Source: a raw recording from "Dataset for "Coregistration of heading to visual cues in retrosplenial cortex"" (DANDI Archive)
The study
Awake mice are head-fixed under a two-photon microscope inside a round, air-floated chamber with visual cues on its wall. Calcium activity is imaged in posterior dysgranular retrosplenial cortex, in local excitatory neurons or incoming axons, to ask how this cortex relates the sense of heading to visual landmarks.

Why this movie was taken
It is one of many recordings across mice, cue sets and ways of changing heading, not chosen for what it shows. Female mouse SKKS091 (Slc17a7-Cre, TITL-GCaMP6s) expresses GCaMP6s in excitatory neurons; brightening reports calcium rises from firing. A motor turns wall and floor around the mouse, with the second of two cue sets, in the first rotation block, lit according to the protocol. Heading changes about 20 degrees/s from 266 degrees at 0 s; full turns end at 18.0, 35.9 and 53.5 s. Cue positions were not recorded. One fluorescence panel, 1.63 µm pixels, about 0.78 mm across; 150 frames, 0.4 s apart, 0-59.6 s, assuming 10 raw frames/s (the file states about 20). Each frame averages four raw frames, cropped, smoothed and corrected for sideways motion; focus shifts and bleaching are not corrected. Contrast is fixed; orientation may be rotated or mirrored. The clip covers only part of the recording.

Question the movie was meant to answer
Does the activity of individual retrosplenial neurons vary with heading relative to the chamber, and is any such pattern consistent across turns?

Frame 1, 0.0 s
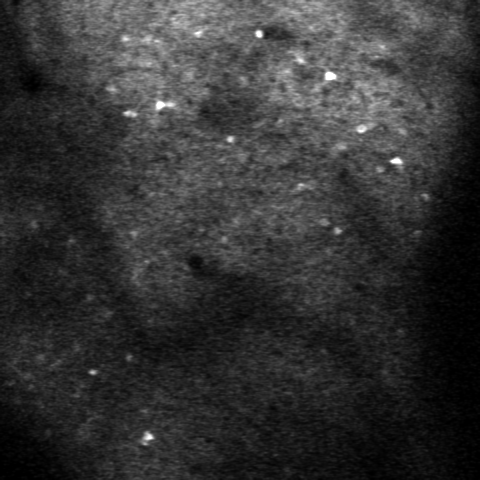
The tissue is posterior dysgranular retrosplenial cortex, which receives visual and head-direction signals and probably helps tie the sense of heading to landmarks. GCaMP6s sits in its excitatory neurons: spikes open voltage-gated calcium channels, calcium binds the sensor, and brightness rises quickly, then decays over roughly a second or more. At 20 degrees/s, that lag should smear a cell's response over tens of degrees and shift it late.

Because the head is fixed while the motor turns wall and floor, the vestibular organs should sense no rotation. Moving cues, and perhaps the floor underfoot, must supply the change in heading. A heading-related neuron should brighten at the same heading on each turn; a neuron driven by arousal or movement need not.

At 266 degrees, about a dozen compact, soma-sized cells stand out, some saturated, while most neurons are too dim to separate from the grainy neuropil of dendrites and axons. This fits sparse firing, but one frame cannot distinguish active cells from those with high resting fluorescence, strong expression or poor calcium control. The dark spots and broad shaded bands are probably blood vessels or their shadows, and uneven illumination or depth may dim the margins, so brightness should be compared within each cell over time.

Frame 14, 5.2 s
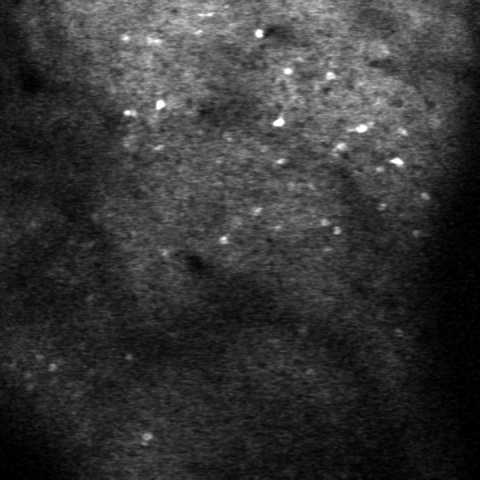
Different retrosplenial neurons become active at different points in the first 104 degrees or so of turning, while others fall quiet, so the active set changes although the tissue stays in place. Among the upper cells, two neighbours of an already bright neuron are lit by 0.8 s. One of them fades by about 4 s, while the other stays bright. A neuron nearer the centre rises sharply at 2.4 s, is close to its maximum by 3.6 s and stays there, and probably fires repeatedly, adding calcium faster than it is cleared. Two cells below it are bright by 3.6 s and then weaken, and another lights up only at 5.2 s.

This staggering argues against one shared arousal signal or a focus shift, and would suit neurons preferring different headings. But two cells bright at the start dim and then recover within this part-turn, so some have more than one active period or fire irregularly. The cell beside the upper dark spot stays bright throughout, so its brightness says little about heading. Only repeats at matching headings, about 18 s later, can separate tuning from chance.

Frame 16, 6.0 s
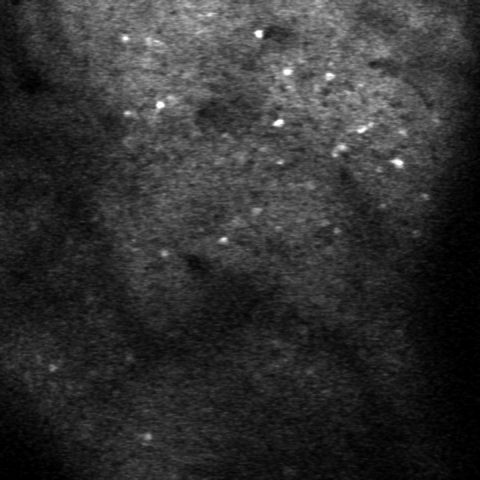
Retrosplenial tissue glows less as a whole over this 16 degrees or so of turning, and several neurons lose fluorescence with it while others hold their level. The neuropil of dendrites and axons dims by about 8% within 0.8 s, in much the same proportion across the field. On the right, a neuron that was saturated at 5.2 s stays bright at 5.6 s and is weaker by 6.0 s. Smaller cells below and beside it fade too, as does one at the left edge of the bright tissue. If these neurons and the fibres around them have stopped or slowed firing, pumps and exchangers would be clearing calcium as GCaMP6s releases it, which fits partial dimming within 0.8 s. The cell beside the upper dark spot and the saturated neuron nearer the centre remain bright, so the decline is not uniform.

Because this dimming is shared by scattered cells and neuropil, it need not reflect heading: a drop in arousal or shared input is more likely. The dark, probably vascular patch dims only in proportion and the fine tissue texture is unchanged, so a large focus shift is unlikely, though more light-absorbing blood or a small focus change could contribute.

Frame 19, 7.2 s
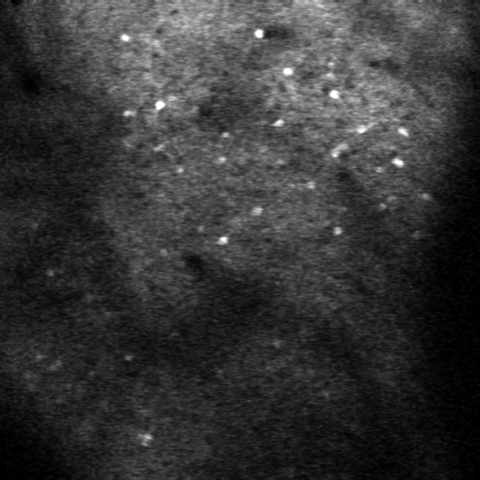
The active set of retrosplenial neurons turns over again as the chamber moves about 24 degrees, from roughly 26 to 50 degrees. On the upper right, a neuron invisible at 6.0 s is faint at 6.4 s, clear at 6.8 s and saturated by 7.2 s, probably because a burst of spikes adds calcium faster than it is cleared. The neuron just above it, only about 30 µm away, fades over the same time. Another cell farther right and one lower down also brighten, mostly by 6.8 and 7.2 s respectively, while a small cell below centre dims.

The neuropil regains its glow by 7.2 s, so the previous dimming was brief and shared. The opposite changes now call for separate inputs to neighbouring cells, and suit cells with different preferred headings. Several weaker cells near the centre emerge together by 6.8 s, perhaps with the same returning shared input; the fine tissue texture is unchanged, so a focus shift is less likely. The neuron beside the upper dark spot stays bright. The newly active cells can be tested near 25 s, when this heading should recur.

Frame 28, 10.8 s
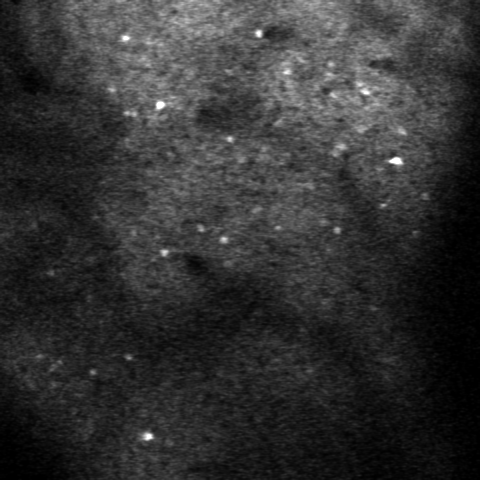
The active set of retrosplenial neurons changes again over about 72 degrees, from 50 to 122 degrees. The upper-right neuron that saturated at 7.2 s stays bright to 8.4 s, falls to about half by 10.0 s and is still above background at 10.8 s. At half height its bright period spans roughly 40 to 105 degrees, a bump that could reflect heading tuning or one burst, with sensor decay probably stretching its late side. The neuron up and to its left lasts longer, weakening mainly after 8.8 s.

Other neurons rise at different times: one near the bottom is brighter by 8.8 s and strong by 10.4 s, while one below centre on the left and one on the upper right are clear only by 10.4 s. The large cell at the right brightens further and stays saturated.

Several weaker central cells also fade as the whole tissue dims by about 6%. Its fine texture is unchanged, so a shared fall in activity fits better than a focus shift, and it does not explain the opposite, staggered changes. The saturated left neuron persists, giving little sign of heading preference so far.

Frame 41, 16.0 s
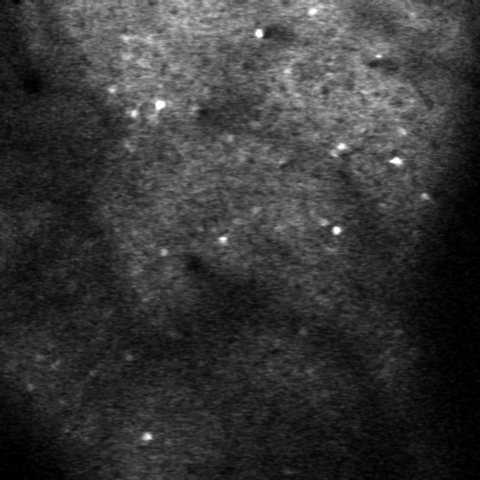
Retrosplenial neurons keep handing activity from one to another as heading moves from 122 to 226 degrees. In the upper right, the neuron that had lit up by 0.8 s and then dimmed brightens again by 11.6 s (138 degrees) and weakens gradually from 12.4 s, just as another to its right reaches its peak. The second fades after 13.6 s and is near background by 16.0 s. Its single, brief rise suits a preferred heading or one burst, with sensor decay probably stretching the fall; the first cell's return shows more than one active period in a turn. The upper-left neuron also fades, mostly by 13.6 s.

Between 15.2 and 16.0 s, several scattered neurons brighten together: one right of centre saturates, one at the top emerges, and others below centre and at the left strengthen. The neuropil brightens by about 8% at the same time, while its fine texture is unchanged, so shared excitation, from a cue or arousal, fits better than a focus shift. Recurrence near 34 s would favour a heading-linked drive.

The large right-hand neuron stays saturated through more than 100 degrees, arguing against narrow tuning, though saturation could hide modulation.

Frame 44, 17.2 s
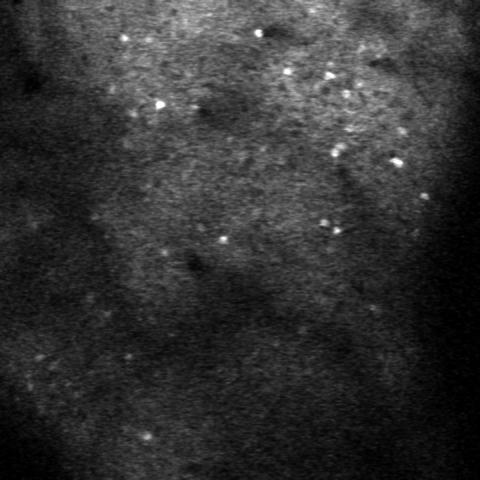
A set of retrosplenial neurons becomes active together as heading moves from about 226 to 250 degrees, just before the first full turn ends. A neuron at the upper left brightens sharply by 16.4 s. Three in the upper right follow, appearing by 16.8 s and strengthening by 17.2 s. Two of these are returning: one was already bright at 266 degrees when the clip began, and the other lit up by 0.8 s, near 280 degrees. They come back a few tens of degrees before those headings, a first, modest hint of heading preference, although their near-simultaneous onset also suits shared input from a cue or arousal.

Other neurons fade meanwhile. The top neuron that emerged by 16.0 s is nearly lost, and the one right of centre weakens while its upper-left neighbour strengthens, so that earlier joint brightening was brief for some cells. In another pair about 15 µm apart, the upper neuron dims as the lower one brightens, mostly by 16.8 s. The fine tissue texture is unchanged, so neighbouring cells probably fire independently rather than swapping by a focus shift.

Recurrence near 35 s would support heading tuning.

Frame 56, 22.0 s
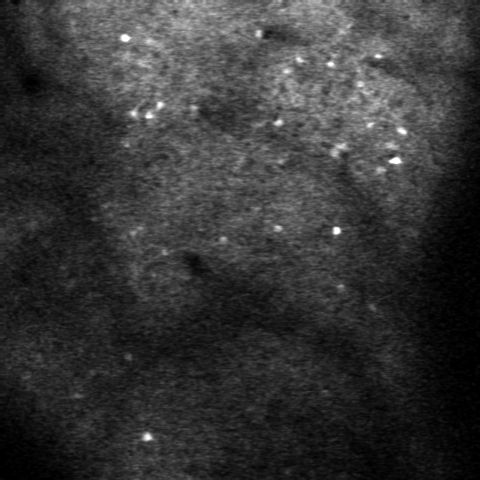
The first full turn ends at 18.0 s, and retrosplenial neurons change partners as the chamber re-enters headings already sampled, reaching about 346 degrees. The upper-right group that switched on near 17 s splits up: one cell is lost by 18.0 s, another by about 20.4 s, and a third stays saturated to about 21 s before fading. A fourth, beside them, joins by 17.6 s and fades only near 22.0 s, so it is lit from about 260 to 348 degrees, much as in the first turn, when it was lit from about 274 to 355 degrees. Another upper-right cell emerges at 21.2-22.0 s, close to the headings where it brightened at 3-4 s. These two are the clearest repeats so far.

Others take over: one beside the right-hand vessel-like spot by 20.4 s, and one lower down climbs from a dip at 18.8 s to saturation. On the left, a long-bright neuron weakens from 20.4 s as a neighbour about 25 µm away emerges.

The neuron beside the upper dark spot also dims from 20.4 s, although it stayed bright at these headings in the first turn. The tissue has moved sideways by 2-3 µm and its fine texture starts to change, so loss of focus may explain this dip and says little about its firing.

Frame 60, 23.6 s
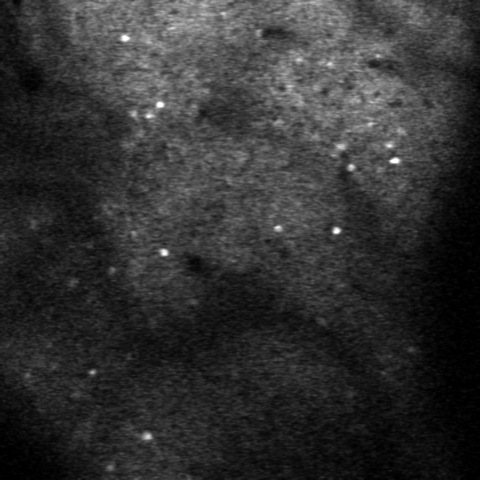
Retrosplenial neurons hand activity on again as heading passes from about 346 through 0 to 18 degrees. A neuron left of the lower dark spot climbs from barely visible at 22.0 s to saturation by 23.2 s, as expected if a run of spikes adds calcium faster than it is cleared. Another, beside the right-hand vessel-like band, appears abruptly at 22.8 s and weakens slightly by 23.6 s, suggesting a shorter burst. A third emerges at the lower left by 22.8 s.

Several upper-right neurons fade together, mostly by 22.8 s, as the neuropil dims by about 10%. Falling shared drive could explain this, but the fine texture of the tissue has also departed from that of the first turn, most strongly at 22.4-23.6 s, so a small depth drift probably contributes. It explains the new bright cells less easily.

The neuron beside the upper dark spot is almost lost by 22.8 s, although it was bright at these headings near 5 s. Its fading keeps pace with the change in texture, so it has probably slipped partly out of focus, and its fall is weak evidence about heading.

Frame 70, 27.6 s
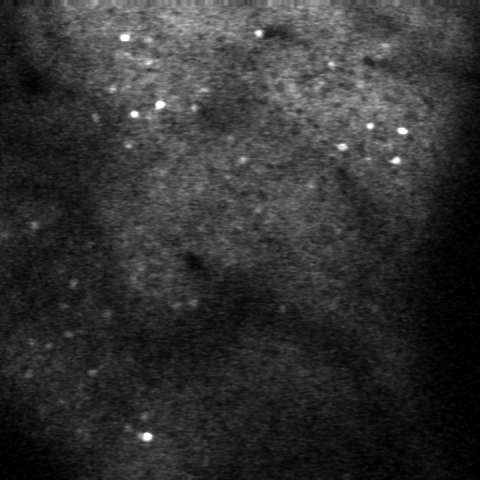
Retrosplenial neurons keep passing activity on as heading moves from about 18 to 98 degrees. The neuron left of the lower dark spot fades from 23.6 s, as expected if calcium is cleared after its burst. Another about 70 µm away emerges by 24.8 s, peaks at 26.4-26.8 s and is lost by 27.6 s; the same cell was lit near 100-130 degrees in the first turn, so it returns roughly 30 degrees early.

The upper-right neuron that burst between about 40 and 105 degrees in the first turn stays near background as these headings recur, so that bump does not repeat. A different upper-right cell is bright from 24.8 to 25.6 s and weakens by 26.4 s. The bottom neuron strengthens by 27.6 s, near the heading where it rose before, a modest hint of recurrence.

The neuron beside the upper dark spot recovers between 24.8 and 26.4 s, as the tissue texture returns to its first-turn state, which suits recovered focus as much as renewed firing.

By 27.6 s several upper-left and right-hand cells brighten together as another upper-left cell disappears. Movement or arousal could excite them, but the padded top edge indicates tissue motion and the texture begins to change, so a focus shift may contribute.

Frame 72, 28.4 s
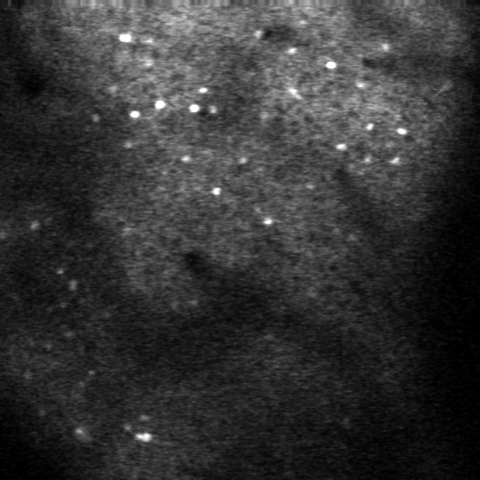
Many retrosplenial neurons brighten almost together as heading moves from about 98 to 114 degrees, mostly in the last 0.4 s. A cell at the left edge of the central dark patch jumps from dim to saturated between 28.0 and 28.4 s, and several nearer the centre appear in the same step. Two others, at the upper left and upper right, climb steadily from 27.6 s, as expected if successive spikes add calcium. Shared excitation from cues, movement or arousal could recruit such scattered cells.

A focus shift almost certainly contributes to that abrupt step: the fine texture of the dim tissue changes far more than at any time in the first 26 s, a slanted, process-like structure, probably a dendrite, appears, and soma-sized dark spots sharpen around it. The neuron beside the upper dark spot fades simultaneously, as does one at the far right, which suits loss of focus.

New cells also emerged near 114 degrees in the first turn (10.4 s), but the cells that appear in this step were dark then, so they are not the same set returning. This is not evidence for heading tuning. A similar rise near 46 s would reopen the question.

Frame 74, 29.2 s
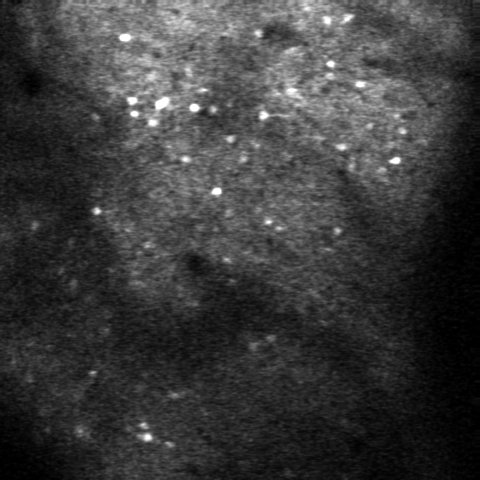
Retrosplenial cortex moves through the imaging plane as heading advances from about 114 to 130 degrees, so much of this turnover need not be a change in firing. The tissue texture departs furthest from its usual state at 28.8 s, and the padded top edge disappears by 29.2 s. In that step, several cells appear together on the upper left, upper right and far left, while others fade sharply, some faster than GCaMP6s usually decays. A thin process, probably a dendrite, emerges beside a central cell that had itself brightened by 28.8 s.

Motion from locomotion or posture is a likely cause, and arousal accompanying it probably excites many cells too: the neuropil brightens by about 10% in the same step, and more than twice as many cells stand out as at 27.6 s.

The neuron beside the upper dark spot is almost lost at 28.8 s and back at 29.2 s, so its fade at 28.4 s was probably loss of focus.

The cell at the edge of the central dark patch stays saturated throughout, as do one near the top left and another below, so their calcium has probably stayed high.

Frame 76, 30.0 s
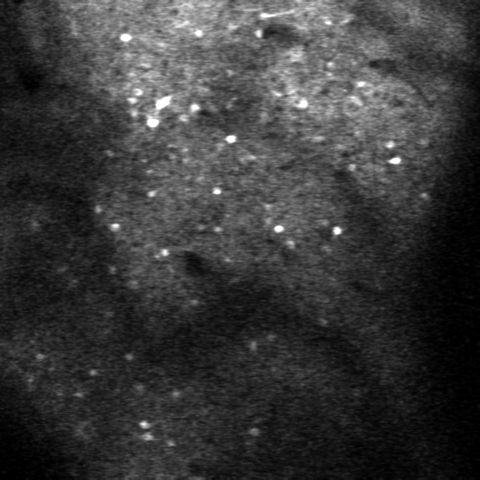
Retrosplenial tissue settles in depth by 29.6 s, as heading moves from about 130 to 146 degrees, and an unusually large set of neurons remains active in it. The central cell with a thin process vanishes between 29.2 and 29.6 s, taking its process with it, which is faster than GCaMP6s usually decays. From 29.6 s the fine texture is steady, resembling but not matching that of the first turn, so the plane has probably come to rest at a slightly different depth.

Firing has probably risen as well. One central neuron goes from faint to saturated by 29.6 s and stays so, as do two lower right of centre, while the neuropil remains well above its usual glow. One of these brightens as a neighbour about 20 µm away fades, a swap that depth alone could produce. A cell just left of the lower dark spot brightens over both steps, which suits accumulating calcium. The elongated upper-left neuron shows more of its processes, and at 30.0 s another bright process, probably a dendrite, appears at the top. A burst of arousal with the movement would explain this shared activity.

The cell at the edge of the central dark patch finally weakens. None of these changes is reliable evidence for heading tuning unless it recurs near 47 s with stable tissue.

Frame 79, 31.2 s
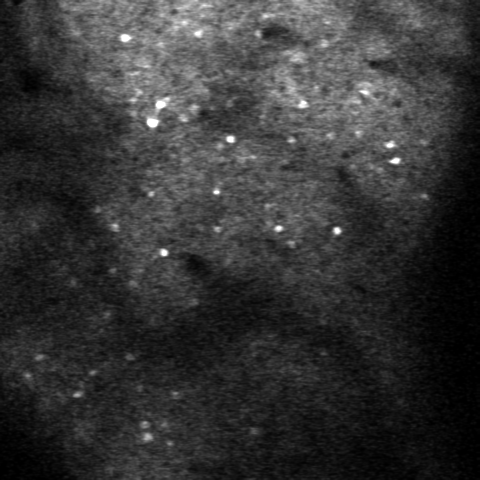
Retrosplenial neurons lose the shared activity that came with the movement as heading moves from about 146 to 170 degrees. Bright cells drop from about 34 at 30.0 s to about 22 at 31.2 s, and the raised neuropil glow falls back over the same second or so, a pace that suits calcium clearance after a common burst. The outer part of the bright process at the top is gone by 30.8 s, while its other end fades more slowly, and the elongated upper-left neuron loses most of its attached process by 31.2 s. The tissue texture changes only slightly, mostly on the left, so slow settling in depth may help but is not the main cause.

Some neurons go against the general dimming. The one left of the lower dark spot keeps climbing to saturation, so repeated firing is likely. On the right, a cell strengthens above a neighbour that stays bright, and two at the lower left emerge or strengthen by 30.8-31.2 s. The cell at the central dark patch's edge fades over three steps, as calcium clearance would produce. The saturated central and upper-left neurons persist, showing little heading preference here.

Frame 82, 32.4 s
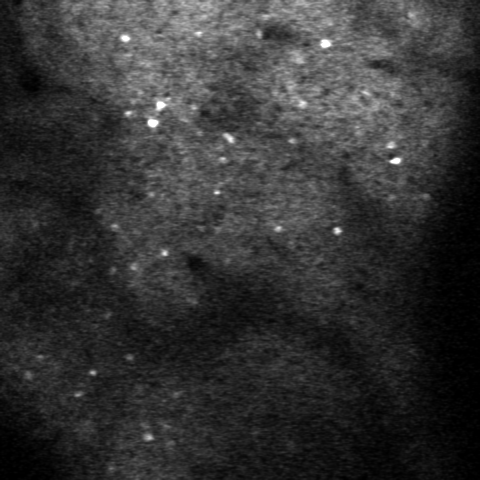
Retrosplenial activity keeps subsiding as heading moves from about 170 to 194 degrees, but one neuron now brightens strongly against the decline. This upper-right cell is faint until 31.6 s, clear by 32.0 s and saturated by 32.4 s. Such a climb suits a burst of spikes loading calcium, with the tissue texture now nearly steady. I noted no comparable rise near 14 s, at the same headings, but the plane has probably come to rest at a different depth since then, so the cell may not have been in view. A repeat near 50 s would support tuning.

The saturated central neuron dims and becomes a slanted, elongated profile between 32.0 and 32.4 s, which firing alone would not readily produce. The focal plane may have moved to another part of the cell, perhaps its proximal dendrite, or to an adjacent structure that outlasts it. Several scattered neurons weaken together, while small cells emerge at the left and below the central one. The neuron left of the lower dark spot fades over three steps, slowly enough for calcium clearance.

The saturated upper-left neurons persist, so any remaining drift must be modest there.

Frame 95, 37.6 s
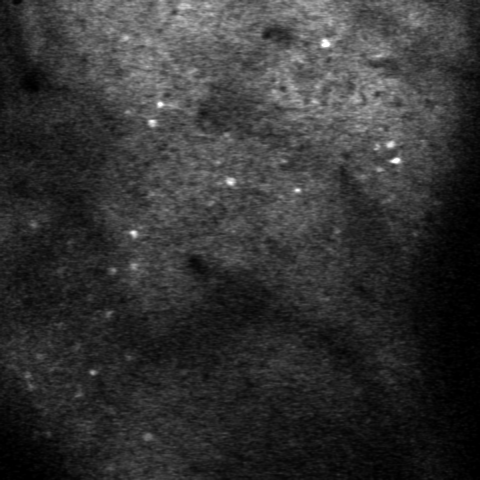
Retrosplenial neurons hand activity on in sequence as heading moves from about 194 through 266 to 300 degrees. At the lower left, one neuron saturates by 33.2-34.0 s and fades after 36.0 s, while another about 50 µm above it emerges by 35.2 s and outlasts it. Near the centre, one rises by 35.2 s, peaks around 36.0-36.8 s and weakens as another appears at 37.6 s. These offset rises suit separate bursts or different preferred headings.

The upper-right neuron that lit up by 32.4 s stays saturated across more than 100 degrees. Repeated firing now fits better than one burst, and narrow tuning is unlikely.

The joint activation seen near 16-17 s in the first turn does not clearly recur at matching headings around 33-35 s; one of its upper-right cells returns only weakly, near 35.6-36.0 s. This weakens a heading-locked account less than it seems, because the tissue still lies in the slightly different plane it reached after the movement near 29 s, so the same cells may be partly out of focus. The neuron beside the upper dark spot is absent for probably the same reason. The upper-left pair dims gradually, and the slanted central profile disappears by 35.2 s, from falling calcium or loss of focus.

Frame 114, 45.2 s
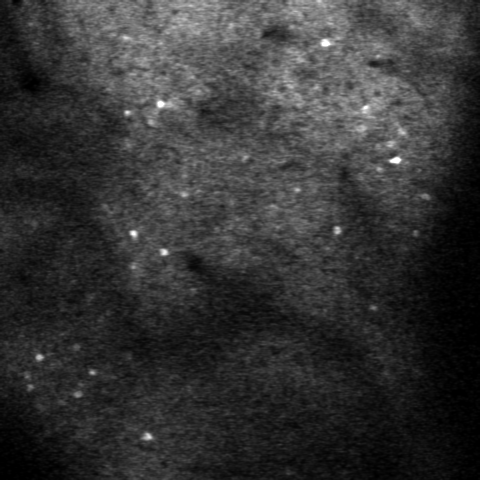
Retrosplenial neurons keep trading activity as heading moves from about 300 through 0 to 96 degrees, and the third turn now separates some candidates. At 38.0-39.2 s (about 314 to 338 degrees), a cluster around the saturated right-hand neuron brightens together, roughly doubling the number of bright cells. With it return an upper-right cell and one right of centre that also brightened between about 320 and 355 degrees in both earlier turns, strongly or weakly. This is the best repeat so far, and a cue crossing the visual field or a true heading preference could explain it.

The bottom neuron stays dim through 41.6 s, is bright by 42.8 s (47 degrees) and remains so at 45.2 s. It also rose near 82-114 degrees in the first turn and strengthened by 98 degrees in the second, though this onset is earlier.

The neuron left of the lower dark spot is absent around 350-23 degrees and rises by 84-96 degrees, as it did in the first turn. In the second it peaked near 10 degrees and again near 170 degrees, which argues against one fixed preferred heading.

Another upper-right neuron peaks at 40.0 s, weakens, rebrightens by 42.8 s and fades, suggesting two bursts. The right-hand saturated cell persists, and two central cells fade early.

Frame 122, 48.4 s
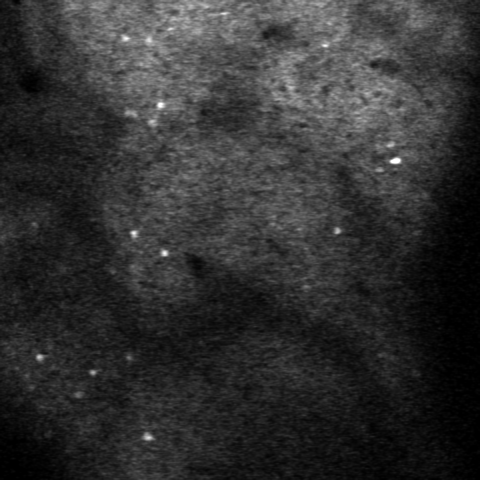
Retrosplenial neurons fall quiet in several places as heading moves from about 96 to 162 degrees. In the upper right, at least three fade over 45.6-46.8 s, slowly enough for calcium clearance, while soma-sized dark spots beside them stay visible. The neuron just above the saturated right-hand cell instead strengthens by 46.4-46.8 s, then weakens, suggesting a brief burst. The top neuron dims only after 47.2 s, as two upper-left cells emerge.

The widespread brightening seen near 98-114 degrees in the second turn does not recur; central cells actually fade. That favours arousal or tissue motion over heading as its cause. Bright processes reappear along the top from 46.4 s, so depth may be shifting again, and the upper-left cells may simply be coming into focus.

The bottom neuron stays active from about 47 to 162 degrees, so any tuning is broad. The neuron left of the lower dark spot also stays bright, overlapping its second-turn activity near 170 degrees, but its activity near 10 degrees in that turn remains unmatched.

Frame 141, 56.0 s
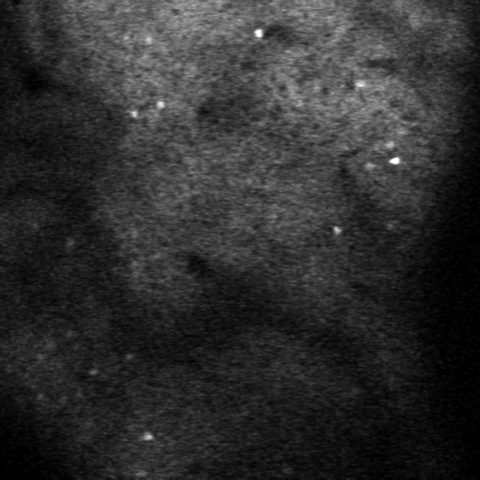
Several retrosplenial neurons fall quiet, then a different scattered group becomes active as heading moves from about 162 through 266 to 316 degrees. The neuron left of the lower dark spot is faint by 49.6 s and lost by 50.8 s, with its upper-left neighbour fading more slowly, as expected if calcium is cleared after firing stops. Bright cells are fewer here than at any earlier time.

Between 53.6 and 54.8 s, the neuron beside the upper dark spot goes from absent to saturated. Another in the upper right emerges by 54.0 s, and an upper-left cell, the right-of-centre cell and the bottom neuron rebrighten. Shared input from cues or arousal could drive this. The tissue texture has also been drifting back toward its first-turn state, so the first neuron, absent since about 31 s, has probably come back into focus, and its return says little about heading.

The upper-right cell is more telling: it lights up near 280 degrees, as it did near 274 degrees in the first turn and 260 degrees in the second. It was not seen at these headings one turn ago, perhaps because of the different plane.

The bottom neuron was dim at 300-316 degrees one turn ago, so its renewed activity weakens the case for heading tuning. The upper-right activation near 194 degrees does not clearly repeat near 50 s. The right-hand cell stays saturated.

